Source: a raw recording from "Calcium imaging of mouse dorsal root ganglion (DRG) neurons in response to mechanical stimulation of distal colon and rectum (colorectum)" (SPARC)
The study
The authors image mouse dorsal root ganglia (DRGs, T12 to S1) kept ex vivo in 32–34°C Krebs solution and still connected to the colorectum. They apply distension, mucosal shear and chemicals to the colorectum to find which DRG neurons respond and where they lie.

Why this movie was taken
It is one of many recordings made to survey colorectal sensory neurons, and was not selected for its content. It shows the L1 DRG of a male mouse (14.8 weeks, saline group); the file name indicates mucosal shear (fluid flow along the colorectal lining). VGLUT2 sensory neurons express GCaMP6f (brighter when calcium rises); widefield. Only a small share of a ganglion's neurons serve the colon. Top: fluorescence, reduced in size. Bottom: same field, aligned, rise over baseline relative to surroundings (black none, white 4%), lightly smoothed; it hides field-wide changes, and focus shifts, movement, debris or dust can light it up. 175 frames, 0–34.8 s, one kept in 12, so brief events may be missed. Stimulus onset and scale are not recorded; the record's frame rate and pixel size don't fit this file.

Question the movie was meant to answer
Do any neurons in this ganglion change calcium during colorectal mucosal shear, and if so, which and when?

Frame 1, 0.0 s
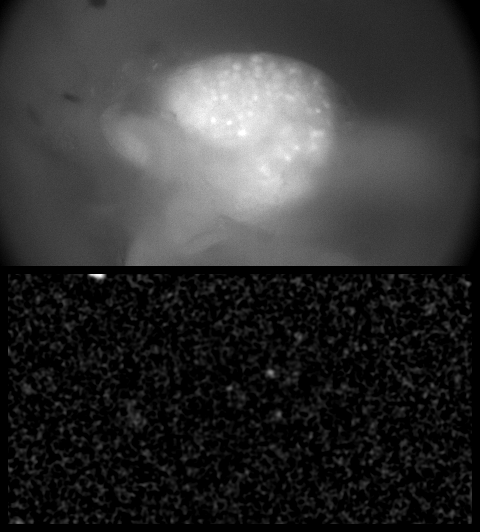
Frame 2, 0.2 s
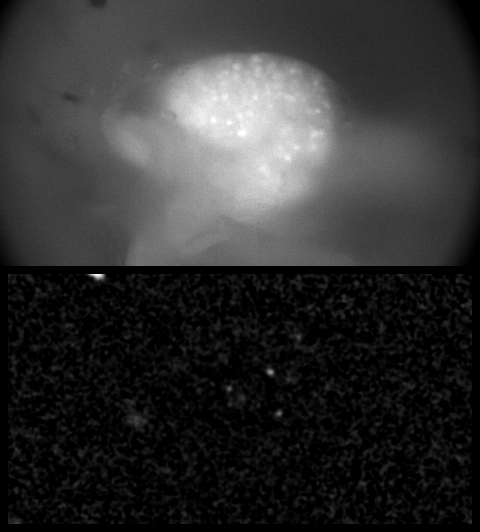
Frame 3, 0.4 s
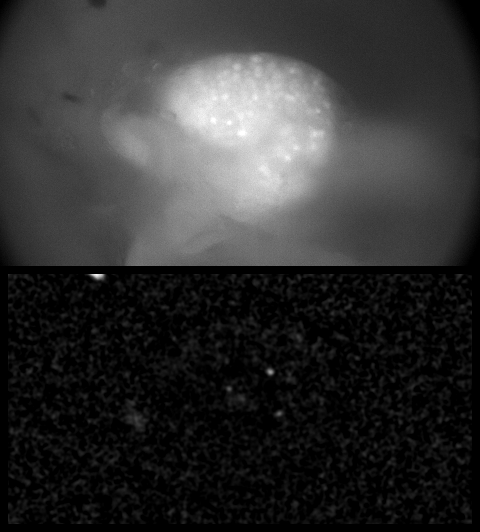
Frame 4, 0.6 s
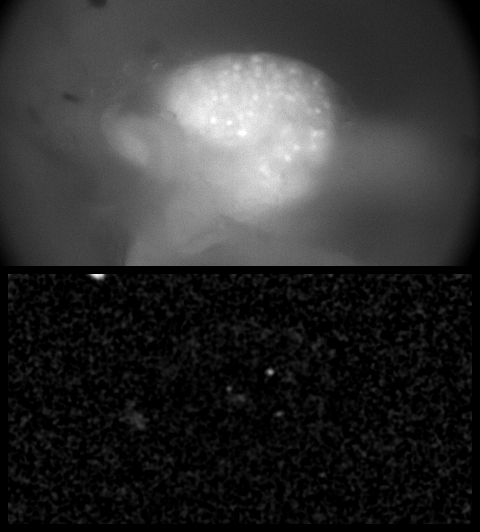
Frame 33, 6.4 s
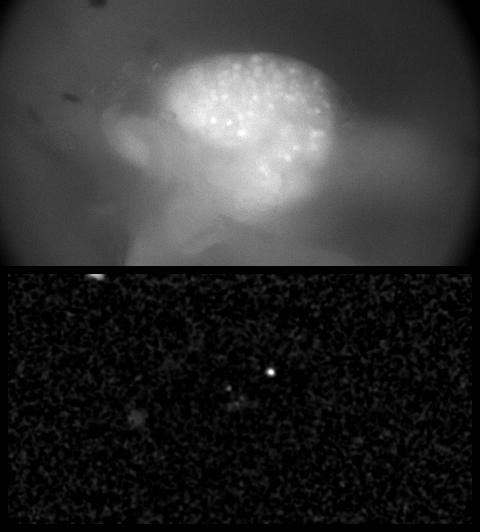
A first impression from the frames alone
One neuron climbs in stages to a plateau lasting seconds, then its decay is interrupted by a sharp rebound. Frames: the soma is already raised at 0 s, brightens between 1.8 and 2.8 s and stays bright to about 6.8 s. It fades by 9.8 s, is clearly brighter again at 10.8 s, then fades. The kymograph shows the same at a fixed position with a soma-sized width. The neighbours do not share it, so defocus or alignment is a poor explanation. Knowledge: somatic GCaMP6f signals sum during repeated firing and decay as calcium is cleared. Inference: repeated bursts or sustained low-rate firing in one afferent, with a late burst at about 10.4-10.8 s. Calcium release from stores could also give a staged rise and rebound without matching spikes. The main rise comes before the continuous tissue shaking, so if shaking marks flow, this activity is ongoing, spontaneous or left over from an earlier stimulus rather than shear-evoked.

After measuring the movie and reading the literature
One ganglion neuron already active before visible shaking
One nerve cell in a ganglion that helps serve the gut was already raised in calcium when filming began, rose to a two-peaked maximum lasting seconds, faded and briefly rebounded, mostly before the tissue shook; it was also raised from the start of the one other recording of this ganglion, which suggests, but does not prove, firing that no recorded stimulus started.

What cannot be tested comes first: there is no stimulus clock, spike recording or drug test, and only one frame in 12. The cause of this event is therefore inferred.

The movie asked whether flow along the colorectal lining excites L1 neurons. One neuron near the centre changes its calcium strongly and alone, mostly at the wrong time for a flow response. It is raised at frame 1, level for about 1.6 s, highest at 3.6 s, dips, peaks again near 5 s, sinks by 10.4 s, jumps at 10.6 s and fades. None of 115 control spots matches the starting elevation, or the rebound at its moment, though one control has a step as large at some other time. Alignment makes no difference. The first reader was right about the course, except that the plateau is two peaks and the 'stages' rest on too few frames.

The tissue trembles faintly from 9-10 s, strongly from 11.8 s to 27.6 s. If that marks flow, the main event came before it. The rebound falls in the onset, and a small rise at 22 s during trembling exceeds all controls, so a flow-related part is possible.

The one other movie of this ganglion, during distension, shows a soma at the same place already raised before anything moves (0 of 115 controls as large), with no significant step at three of the five tissue shifts tested and only marginal ones at the others. It falls at 31-34 s. Against full independence, it is slightly brighter mid-distension, as only 2 of 115 controls are, and that gain is off-centre and may mix in a neighbour. The fall also comes about 2 s after the last shift.

So for 1 cell in 2 recordings, the raised state did not begin with a visible stimulus. Intermittent ongoing firing explains this best, at about 65%: here spikes raise fluorescence by 3% or more, decay in 1-2 s and sum above 0.5 Hz. An after-effect of an earlier stimulus is the main rival, because the interval between recordings is unknown. Store release is not needed but untested.

The source paper and its predecessor describe evoked responses only, in the parts read and words searched. The kind is known: spontaneous calcium activity occurs in ganglia in vivo, some in control mice, and colonic nerves discharge at baseline ex vivo. What is left is one example with a practical caution: 'pre-stimulus' brightness is not always a quiet baseline. That the cell serves the colon is not shown. The full-rate recording with the valve log, and a nerve block, would decide.

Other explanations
1. After-effect of an earlier stimulus, about 17%. For: file numbers suggest distension before shear; the gap is unknown. Against: the cell was rising again from 1.6 s, and it had fallen to a low level at the end of the distension movie.
2. Shear-evoked, with flow starting before visible shaking, about 10%. For: onset not recorded; the rebound, the 22 s rise and the slight extra brightness during shaking. Against: raised at frame 1, and near its low level while the tissue shakes. A mixed case (ongoing main event, flow-related rebound) is not excluded.
3. Spike-independent calcium release, about 6%. Untested; not required by size or decay.
4. Illumination onset, about 1%. Against: rise begins 1.6 s in; the cell stays high for 30 s in the other movie.
5. Focus, alignment, dust, bleaching or projection, about 1%. Against: flat controls, fixed soma shape, unaligned trace identical.
Also possible: part of the distension-movie signal belongs to an overlapping neighbour, which would weaken the repeat but not the main event.

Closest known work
Nearest: PMC11017743 (opened). Same: spontaneous calcium activity in intact-ganglion sensory neurons, including 10.2% of neurons called active in control mice, and the warning that a firing cell's baseline is not its true baseline. Differs: in vivo L4, GCaMP6s, inflamed skin/joint, lidocaine test.
PMC6513768 (opened): same line and stimuli, lumbosacral; spikes of 3% or more, decay 1-2 s, summation above 0.5 Hz; evoked only, no match for 'spontaneous' or 'ongoing'.
PMC7991386 (opened): source paper, evoked only.
PMC6971316 (opened): baseline discharge of the colonic splanchnic nerve ex vivo, multiunit, subtracted.
PMC6288476 (opened): review, no matching passage.
PMC12140901 (abstract only): clustered spontaneous firing after nerve injury.
Left as new: one uninjured L1 cell in the ex vivo colorectal preparation already raised at the start of two recordings; an example, not a new phenomenon.

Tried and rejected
Spike deconvolution at five decay times: event times and rates change with the assumption, so no spike count is claimed. Exponential fit of the 5.6-10.4 s fall gave 15 +/- 16 s (near-linear), and of the rebound 1.7 +/- 1.3 s; neither is relied on. Weak spots at (122,229), (137,241) and (133,238) do not share the event; (122,229) falls about 4% after 29 s, not pursued. The all-movie count of cells raised at frame 1 failed its own positive control. The first distension-step claim, that the elevation is wholly indifferent to distension, was narrowed after a check. The brightening top row of the image from about 12 s is an edge effect away from the cell.
Could processing have made it? The bottom panel (background-subtracted, smoothed) exaggerates smoothness, but the event is in the upper panel without it. That panel is 8-bit, reduced in size and keeps one frame in 12: this cannot create a single-soma rise lasting seconds, but it can hide single spikes and make a spike train look like a plateau, 'stages' or a sharp rebound.

